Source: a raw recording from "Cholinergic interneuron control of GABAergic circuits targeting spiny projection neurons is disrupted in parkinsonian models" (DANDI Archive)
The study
The authors ask how striatal cholinergic interneurons, which release acetylcholine, control GABAergic circuits onto spiny projection neurons, and compare healthy mice with Parkinson's disease models.

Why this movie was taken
It is one of many repeated trials, from control and model mice, imaging electrically evoked acetylcholine release; it was not chosen for what it shows and may be uneventful. This is a control C57BL/6 male (mouse 2, slice 1, field 3, trial 2), in a 280 µm sagittal live brain slice. GRAB-ACh3.0, a membrane sensor, brightens when it binds extracellular acetylcholine. Left: fluorescence, fixed contrast. Right: dF/F against the 3 s before the pulse, black -20% to white +150%. The field is a disc 50 µm across (displayed pixel 0.13 µm); the corners and central dot are unscanned. The clip runs 0-9.504 s, 186 frames about 0.05 s apart. A single electrical pulse from a bipolar electrode outside the field is logged at 4.95 s (about frame 97). Three-frame smoothing slightly blurs timing, spatial smoothing hides fine detail, and flicker is photon noise; motion and bleaching are uncorrected. Any drug in the bath is not stated here. No structures are labelled.

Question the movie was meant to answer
Does the sensor signal change around a single electrical pulse in control striatum, and if so when, where and for how long?

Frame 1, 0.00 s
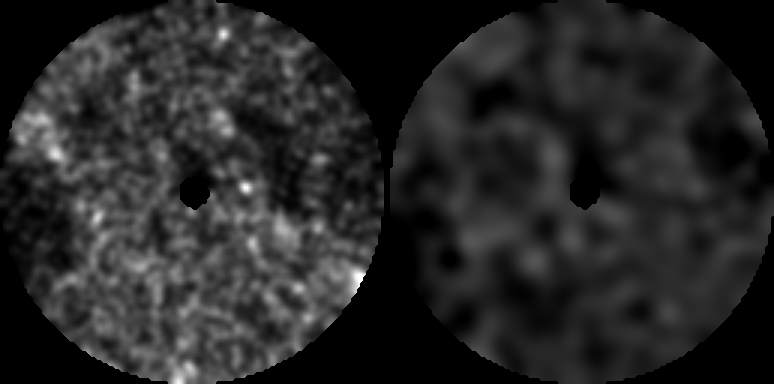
Striatal neuropil is at rest here, with GRAB-ACh3.0 on cell membranes reporting whatever acetylcholine reaches them. The sensor lights a dense, granular mesh, probably fine dendrites and axons packed too tightly to resolve. Dimmer patches several micrometres across probably mark cell bodies, fibre bundles or vessels that carry little sensor membrane; nothing here identifies them.

In striatum generally, cholinergic interneurons are only about 1-2% of neurons, but their axons branch so densely that almost any 50 µm field should contain release sites. Many fire spontaneously in slices. Released acetylcholine acts on nicotinic receptors, including those on GABAergic interneurons, and on muscarinic receptors, including autoreceptors that restrain further release, while acetylcholinesterase clears it quickly. The coming pulse should excite cholinergic axons directly and perhaps recruit interneurons through other inputs, testing how much acetylcholine this healthy circuit releases and how fast it clears.

Almost five seconds before the pulse, dF/F lies close to baseline across the field, with weak mottling that photon noise in the dim areas can explain, so no release event stands out. Because dF/F is relative to the pre-pulse period, a steady acetylcholine tone could still be present and go unseen.

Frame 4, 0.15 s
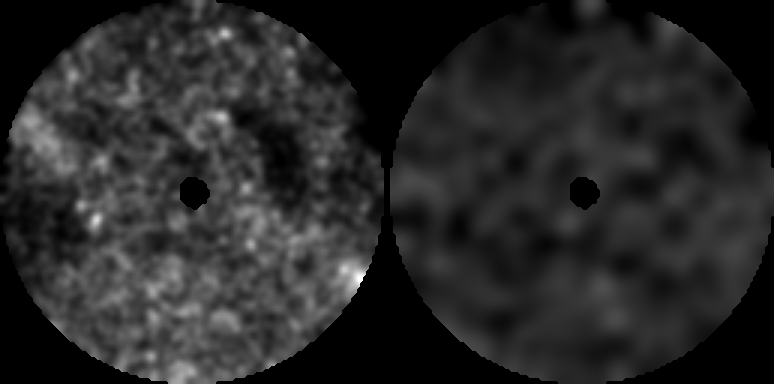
The cholinergic axons in this field remain without a detectable release event, and the neuropil sits near its pre-stimulus level. Faint patches of higher and lower dF/F rearrange from frame to frame instead of growing in one place, so photon noise explains them better than local transmitter puffs. A small bright spot near the centre of the field also fades without a matching, lasting dF/F change, so it is not convincing evidence of acetylcholine falling.

The field average is a few percent above the pre-pulse baseline, about +4%, rather than exactly at it. Other control fields start similarly high, so this probably reflects sensor that has not yet bleached, although a slightly higher acetylcholine tone would look the same.

The large dim patches keep their shape and position, which supports the idea that they are structures poor in sensor membrane. Spontaneous firing could still be sustaining a steady tone, or releasing amounts too small to detect here.

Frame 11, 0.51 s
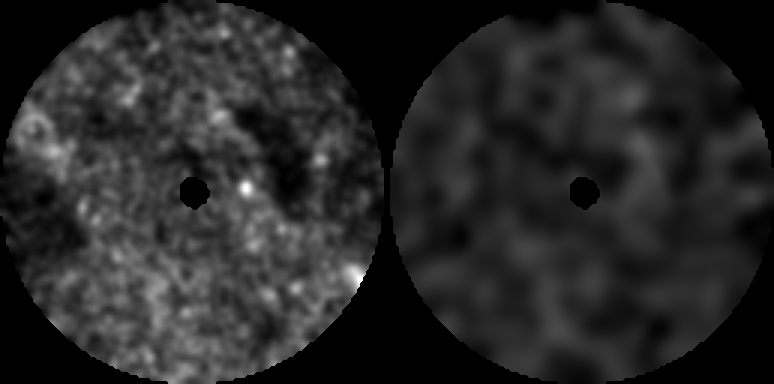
The cholinergic axons still produce no detectable acetylcholine rise, and the neuropil holds its resting level more than four seconds before the pulse. Spontaneous release strong enough to load the sensor would be expected to brighten a patch and then decay over several frames. Instead, weak dF/F patches keep rearranging about a field average roughly 5% above the pre-pulse baseline, the same slight excess as at the start.

One compact spot beside the elongated sensor-poor area near the centre does look brighter by 0.51 s, having been visible more faintly for several frames. The strongest dF/F in this frame, a streak reaching about +40%, lies near it, but single-frame peaks of that size have already appeared elsewhere in the field. The spot is probably a small, sensor-rich piece of membrane or an aggregate, its brightness varying with photon noise or slight focal movement. A very local release event cannot be excluded, but it would need to rise above its own usual brightness and persist or recur to be convincing.

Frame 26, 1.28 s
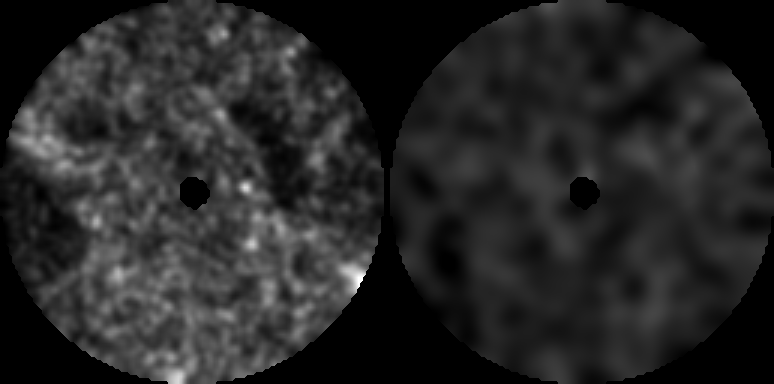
The cholinergic axons still give no detectable release event, and the neuropil stays near its resting level through 1.28 s, more than 3.5 s before the pulse. The weak dF/F patches, including a brief streak near the field's edge at 0.92 s, do not persist or spread as a sensor transient should. The field average does drift, slipping from about +5% at 0.3-0.5 s to about +2 to +3% now. A slow, shared fall of this kind also opens other control recordings, so bleaching is the likelier cause, although a gradual fall in acetylcholine tone cannot be excluded.

The compact spot beside the elongated sensor-poor area stays in place throughout, brighter or dimmer but without a lasting dF/F rise. This favours a fixed, sensor-rich piece of membrane or an aggregate over a release site, since release would need a rise above the spot's own baseline. Small or steady acetylcholine release remains possible.

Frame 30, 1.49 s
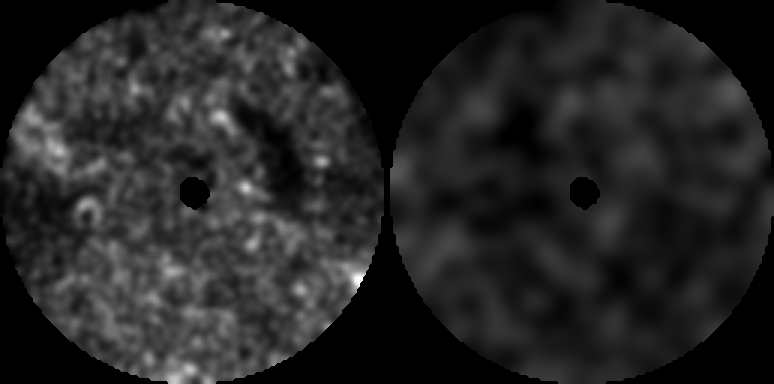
The neuropil stays at its resting acetylcholine level at 1.49 s, and the cholinergic axons still give no detectable release event. The field average is about +1 to +2%, continuing its slow decline, and dF/F patches again rearrange without growing.

Two small bright spots at the border of the large sensor-poor area appear joined into a ring about 3 µm across. A membrane sensor would outline a process or swelling cut in cross-section this way, but photon noise makes ring-like patterns almost as strong elsewhere in typical frames, so two fixed spots bridged by noise is the simpler reading. The sensor-poor area beside them brightens only within its usual frame-to-frame range.

The tissue has not moved sideways, and its fine pattern matches that of neighbouring moments about as well as usual, so a change of focus is not needed to explain these differences. The low dF/F patch above the centre is likewise better read as noise than as a local fall in acetylcholine.

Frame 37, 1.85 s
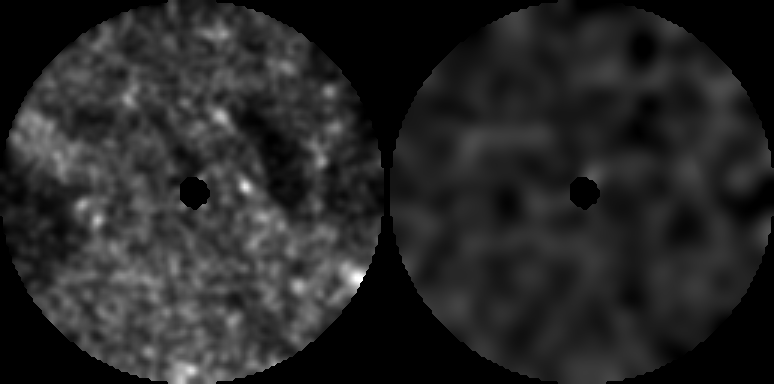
The cholinergic axons still give no detectable release event, and the neuropil stays at its resting level about three seconds before the pulse. The strongest candidate, a patch near the field's edge beyond the elongated sensor-poor area, brightens in dF/F to about +40% at 1.59-1.64 s but is back near zero at 1.70 s and below baseline by 1.75 s. Acetylcholine leaving the sensor should let dF/F settle to baseline, not swing beneath it within 0.1 s. The patch also sits in dim tissue at the rim, where few photons exaggerate dF/F; the same explains the brief low patch over the elongated sensor-poor area at 1.75-1.80 s.

The ring at the border of the large sensor-poor area separates by about 1.6 s into its two small spots, while the low dF/F patch above the centre disappears. This quick reversal fits photon noise joining two fixed bright points, so the ring need not have been a real membrane profile.

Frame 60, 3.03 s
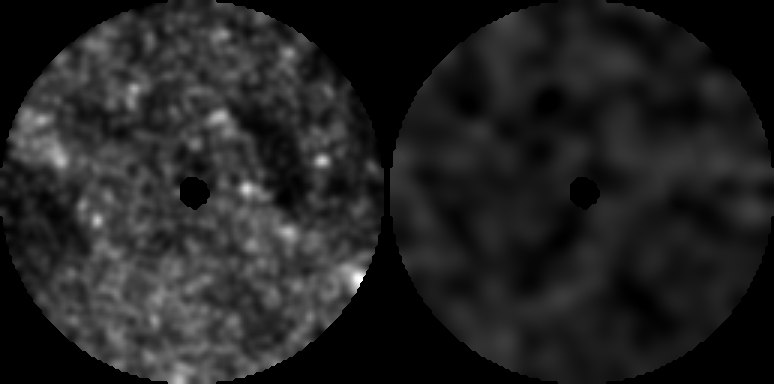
The cholinergic axons still produce no detectable release event, and the neuropil holds its resting level to 3.03 s, about two seconds before the pulse. Two weak dF/F patches last longer than most. One, beside the elongated sensor-poor area, appears at 2.47 and 2.62 s but is gone by 2.83 s. Another, near that area's upper end, is faintly present at 2.83 and 3.03 s. Neither spreads or clearly exceeds the surrounding mottling, so noise remains the simpler reading, though a very small local release cannot be ruled out for the second unless it fades.

The elongated sensor-poor area, the compact spot beside it and the bright membrane at the field's edge all keep their places, supporting brief jitter or noise at 1.49 s over lasting drift. Most of this interval now falls inside the baseline window, so near-zero average dF/F is partly built in. It shows stability within the window, not absence of acetylcholine tone.

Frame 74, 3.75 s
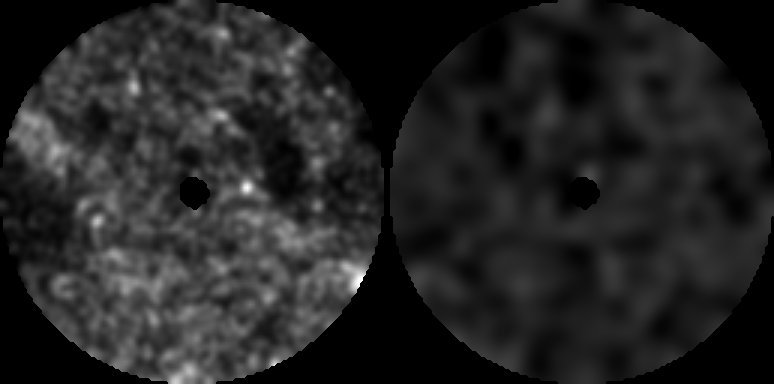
The cholinergic axons still give no detectable release event, and the neuropil holds its resting level to 3.75 s, about 1.2 s before the pulse. The weak dF/F rise near the upper end of the elongated sensor-poor area, left open at 3.03 s, is replaced by low dF/F nearby at 3.29 s. It neither spread nor decayed slowly, so noise is now the better reading.

At 3.75 s several low dF/F patches appear above and beside the centre, one over a spot where the neuropil itself looks darker. They were absent at 3.65 s, and a real fall in acetylcholine tone would probably dim the sensor more gradually and broadly. Photon noise or brief jitter explains them better. Small ring-like outlines also come and go, further weakening the case that the ring at 1.49 s was a membrane profile. The large sensor-poor areas and compact spot stay in place, so any pulse response can be compared against largely stable tissue.

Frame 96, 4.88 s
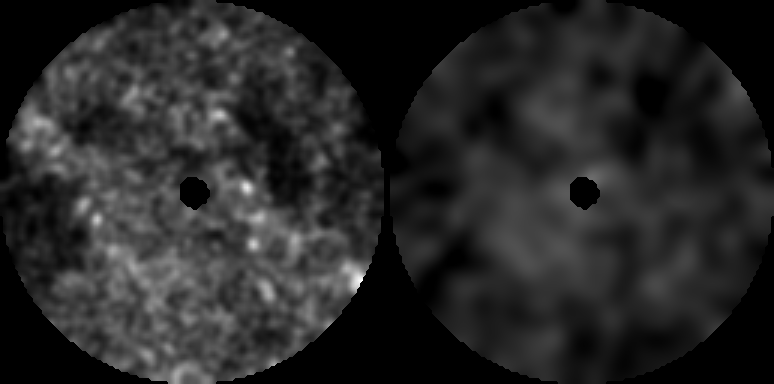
The cholinergic axons give no convincing release event through 4.83 s, but at 4.88 s the neuropil shows its broadest dF/F rise so far. The low patches of 3.75 s have not persisted, as expected for noise. The new rise lifts the field average by only about 5%, but it is organised: tissue within roughly 10 µm of the centre is up by about 13 to 19%, while the outer part of the disc has not changed. The landmarks hold their places, so gross movement is an unlikely cause.

The rise is nominally about 0.07 s before the logged pulse, so the pulse cannot be credited with it outright. Three-frame smoothing mixes in a quarter of the next frame, which may span the pulse, so this could be the leading edge of evoked acetylcholine binding the sensor. The centre-first pattern fits that: two other control fields show it in the same frame, as expected if each scan reaches the centre last. A local release at the centre or a chance fluctuation remains possible. If acetylcholine is rising, the following frames should strengthen it across neuropil and then decay; if not, it should vanish.

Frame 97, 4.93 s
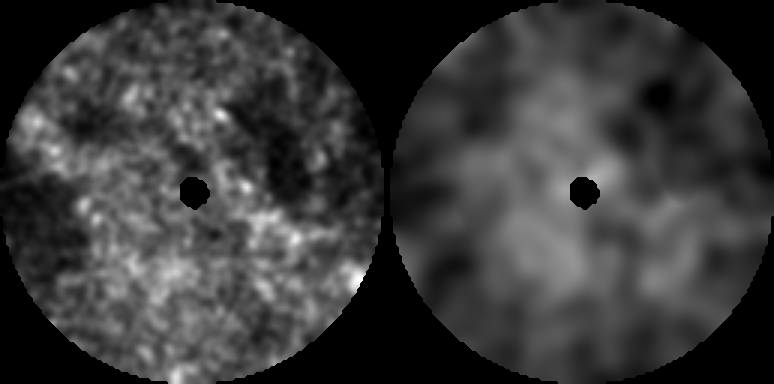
Acetylcholine is now probably rising through the striatal neuropil, because the modest dF/F increase at 4.88 s strengthens at 4.93 s instead of vanishing as the earlier mottling did. The sensor reaches about +45 to +55% around the centre but only about +14 to +18% in the outer tissue, a typical value near +23%, and GRAB-ACh3.0 fluorescence itself brightens in the same neuropil. The sensor-poor areas stay low and the bright landmarks hold their places, which argues against tissue movement.

The centre-first pattern should not be read as transmitter spreading outward. Allowing for the smoothing, the rise at 4.88 s belongs to this scan, which holds about +60% near the centre and essentially none beyond about 16 µm. Other control fields show the same pattern, so the scan probably reached the rim before the pulse and the centre after it. Where release sites lie therefore cannot be judged from this frame.

Nominally this is still about 0.02 s before the logged pulse, but the scan can span it. An evoked response is therefore now the better reading of the 4.88 s rise too, though spontaneous release is not strictly excluded. Its peak and decay remain to be seen.

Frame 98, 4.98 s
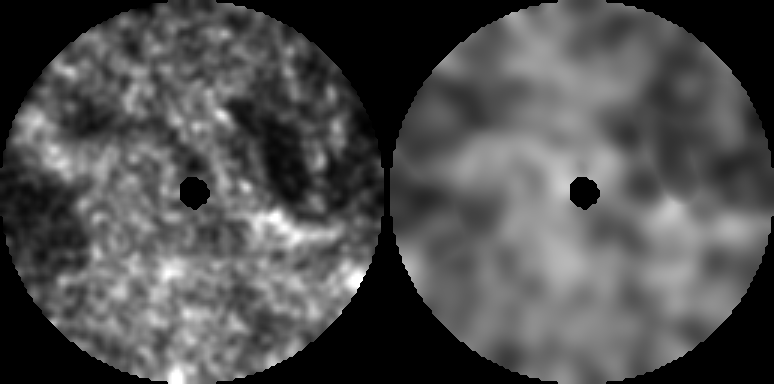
Acetylcholine has now bound the sensor across the striatal neuropil, and at 4.98 s, the first frame nominally after the pulse, the rise is stronger and field-wide. Half of the field lies between about +37 and +70% dF/F, with a typical value near +53%. The largest gain is in the sensor-rich neuropil below the elongated sensor-poor area, where a patch at that area's lower end exceeds about +100%. Neuropil there also brightens in raw fluorescence without moving.

Three successive increases make chance noise very unlikely, and the timing favours evoked release. The outer tissue that lagged at 4.93 s is catching up, at about +45 to +50% against +63 to +75% nearer the centre, as expected if the rim was scanned just before the pulse one frame earlier. It need not mean a wave travelling outward. Smoothing also stretches the climb: near the centre most of the rise was already present in the previous scan, so the sensor probably loaded within about one frame. This fits many release sites contributing nearly together, although faster steps between them cannot be resolved, and local hot spots could still reflect noise or uneven sensor. No decay is visible yet.

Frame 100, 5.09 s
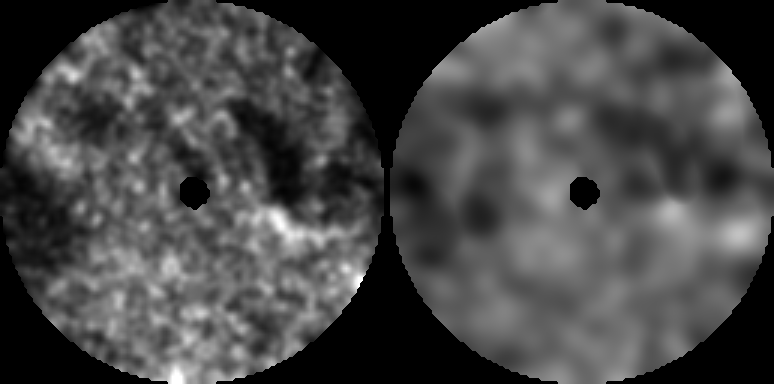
Acetylcholine has probably stopped accumulating, and the neuropil is now past its peak sensor response. Typical dF/F is roughly level from 4.98 to 5.03 s, at about +53 to +57%, then drops across most of the field to about +43% by 5.09 s. Raw neuropil fluorescence dims too, while the landmarks stay put, so movement is an unlikely cause. This fits one brief, synchronous burst followed by diffusion away and breakdown by acetylcholinesterase. In other striatal slices an acetylcholinesterase inhibitor prolongs this sensor's electrically evoked signal (PMC13449880), whereas modelling suggests diffusion dominates close to release sites (PMC8878708).

The brightest compact spots, including the one beside the elongated sensor-poor area and the pair at the large area's border, barely brightened while neuropil around them rose by half. They are probably autofluorescent granules or internal sensor that acetylcholine cannot reach, rather than responsive surface membrane.

Patches at the lower end of the elongated sensor-poor area and nearby at the field's edge stay near +100%, while tissue beside the large sensor-poor area is low. Stronger release, slower clearance, uneven sensor or a dim baseline could explain the difference.

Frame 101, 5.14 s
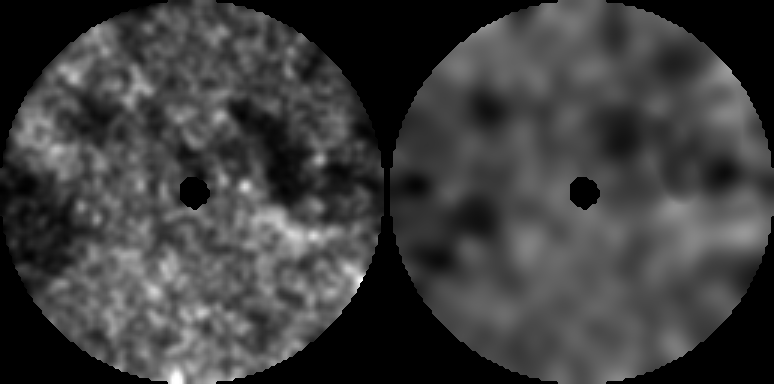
Acetylcholine is still leaving the sensor about 0.2 s after the pulse, as a second consecutive fall takes typical neuropil from about +43% to about +31% dF/F. The fixed landmarks hold their places, so real signal loss is more likely than movement. A second step down also makes noise a weaker explanation for the first; each step has removed about a quarter of the remaining signal.

The patches at the lower end of the elongated sensor-poor area and nearby at the field's edge now dim as well, to roughly +70%. This weakens the idea of slower clearance there: they seem to share the general decay from a higher starting point, through stronger local release, uneven sensor or a dim baseline.

Low patches beside the large sensor-poor area and above the centre already sit near baseline, but the former lie in dim tissue where noise is large. Most neuropil remains elevated, probably because sensor unbinding outlasts free acetylcholine.

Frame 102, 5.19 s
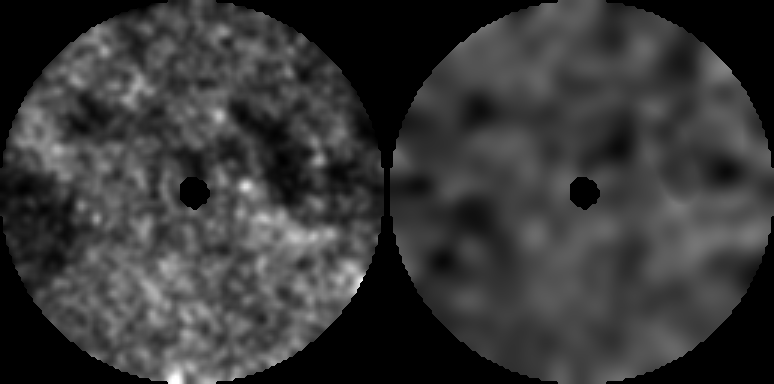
Acetylcholine continues to leave the sensor at the same proportional rate: typical neuropil slips from about +31% to about +23% dF/F, again losing roughly a quarter of what remained. The step is smaller than the two before only because less bound acetylcholine is left, as expected for a single exponential decay. The patches at the lower end of the elongated sensor-poor area and near the field's edge fall with it, to roughly +45 to +55%. This supports a shared decay from a higher local peak.

The typical rise has now lost more than half its size within about 0.16 s of the peak. Because the sensor lags the transmitter, free acetylcholine has probably fallen at least as fast, through acetylcholinesterase and diffusion. No second rise follows, so there is no sign of a further release burst; muscarinic autoreceptors could help restrain one, but this trial does not test that.

Low patches beside the large sensor-poor area largely persist, though smoothing shares light between neighbouring frames, so their persistence is weak evidence of different clearance. The signal remains above baseline across most neuropil.

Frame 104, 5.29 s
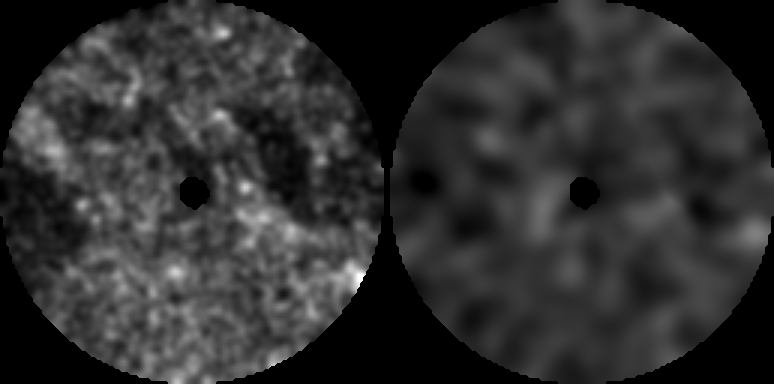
Acetylcholine keeps leaving the sensor, and about 0.34 s after the pulse most neuropil retains only a small response. Typical dF/F falls from about +23% to +13%, a steady decline through 5.24 s. Only about a quarter of the peak remains after roughly 0.25 s, a decay time constant near 0.18 s. The sensor cannot have unbound more slowly than this, so its lag leaves room for free acetylcholine to have cleared faster still. Bath temperature, the amount released and any drug in the bath could all shift this rate, and this trial cannot separate them. The fixed landmarks again argue against movement.

The low patch above the centre now blends into its surroundings, and the one beyond the elongated sensor-poor area has shifted, so both look more like noise than sites of faster clearance. Patches beside the centre and near the field's edge still reach about +40 to +60%. The edge patch overlaps tissue that responded strongly earlier, but with the average so low, both need to persist before they can suggest lingering acetylcholine.

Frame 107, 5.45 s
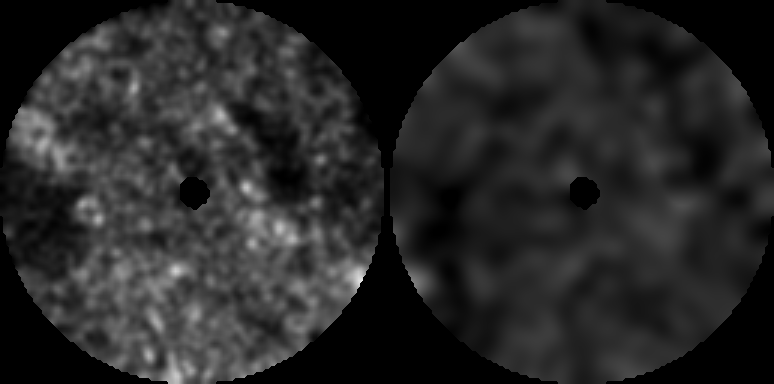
Acetylcholine has now largely left the sensor, and about half a second after the pulse the neuropil is close to its resting level. Typical dF/F slips from about +13% at 5.29 s to about +5% at 5.45 s, in smaller steps than the early fall, as expected when the last occupied GRAB-ACh3.0 unbinds. No second rise interrupts it, so this trial still shows one brief release episode.

The patches beside the centre and near the field's edge shrink and largely fade by 5.45 s, so neither supports lingering acetylcholine. A new patch at the edge below the large sensor-poor area lies in isolation and needs to persist to count.

The two fixed spots at that area's border again look joined into a ring about 3 µm across at 5.39 and 5.45 s, without a matching dF/F rise. The pattern is no stronger than rings that noise forms elsewhere, so it adds no evidence of release and little for a membrane profile.

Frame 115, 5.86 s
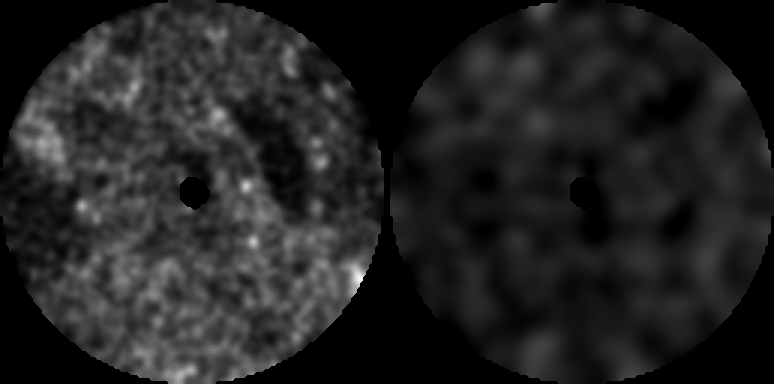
Acetylcholine bound to the sensor has returned to about its pre-pulse level, so the evoked response lasted roughly 0.7 s. Average dF/F slips from about +5% at 5.45 s to near zero by about 5.65 s, then sits between about -2 and +2% to 5.86 s. The sensor outlasts free transmitter, so acetylcholine itself was probably cleared sooner. The last values, about 2% below zero, continue the slow decline already present before the pulse, so they need not mean that cholinergic interneurons have paused. Any average dip larger than about 3% would have stood out; a smaller one would be lost.

The isolated edge patch fades, so it does not support local release. The ring at the large sensor-poor area's border separates again into spots that stay in place.

Low dF/F at the lower end of the elongated sensor-poor area at 5.86 s lies where so little light is collected that photon noise explains it better than a local acetylcholine fall.

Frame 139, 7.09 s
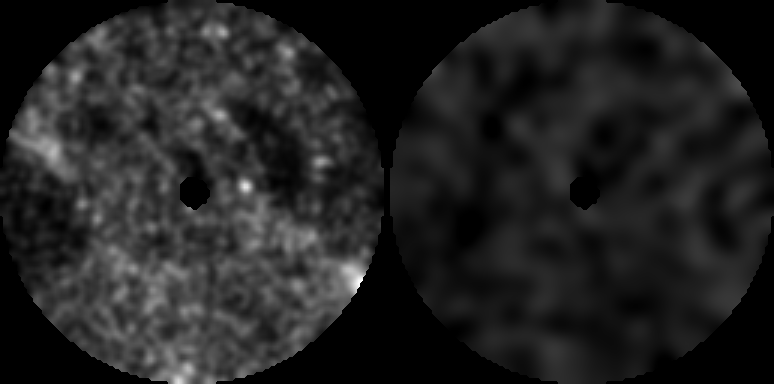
The striatal neuropil stays close to its resting level from 5.86 to 7.09 s, so the single pulse has left no detectable lasting change in acetylcholine about 2.1 s later. Average dF/F lies about 1 to 3% below zero, with no second release. This shallow deficit lies on the same slow decline that took the field from about +5% at the start to about -1% just before the pulse. Mild bleaching is therefore a better explanation than cholinergic interneurons falling silent after the burst, though a slow fall in tone would look similar. A brief or small pause could still be hidden by noise.

Low dF/F patches come and go, including one in the dim tissue beside the large sensor-poor area at 6.88 s that is weaker and displaced by 7.09 s, so none supports local loss of acetylcholine. The low patch below the elongated area at 5.86 s is gone by 6.06 s, as expected for noise.

A faint ring at the large area's border at 6.47 s is weaker than patterns noise forms elsewhere, so it does not establish a membrane profile there.

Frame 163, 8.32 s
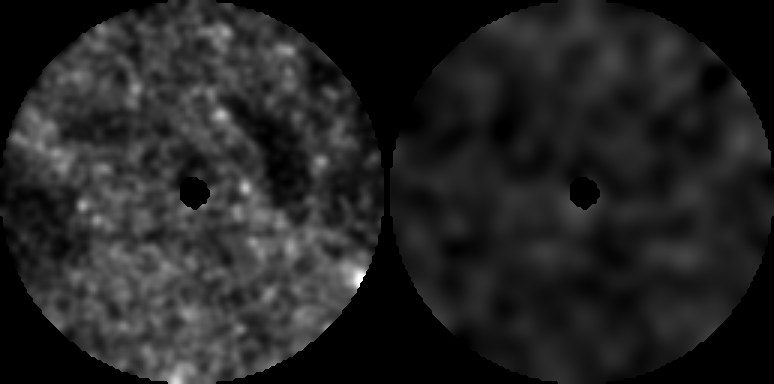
The striatal neuropil stays close to its resting acetylcholine level to 8.32 s, about 3.4 s after the pulse, with average dF/F around -2% on the same slow decline. No rebound release or sustained dip departs from that decline, so any tone maintained by spontaneously firing cholinergic interneurons is probably close to its pre-pulse level, though changes of a percent or two would be hidden.

Brief dF/F patches, such as one above the centre at 7.29 s, a streak across the elongated sensor-poor area at 7.71 s and a low patch around the centre at 7.91 s, do not persist. Noise remains the simplest reading, but the evoked signal here halved in about 0.16 s, so tiny, brief release could fade almost as fast and is not excluded.

At the large sensor-poor area's border the two bright spots recur from 7.50 to 8.32 s, briefly bridged around 7.9 s. They barely brightened during the evoked response, so they are probably autofluorescent granules or internal sensor, and the closed outline was probably noise.

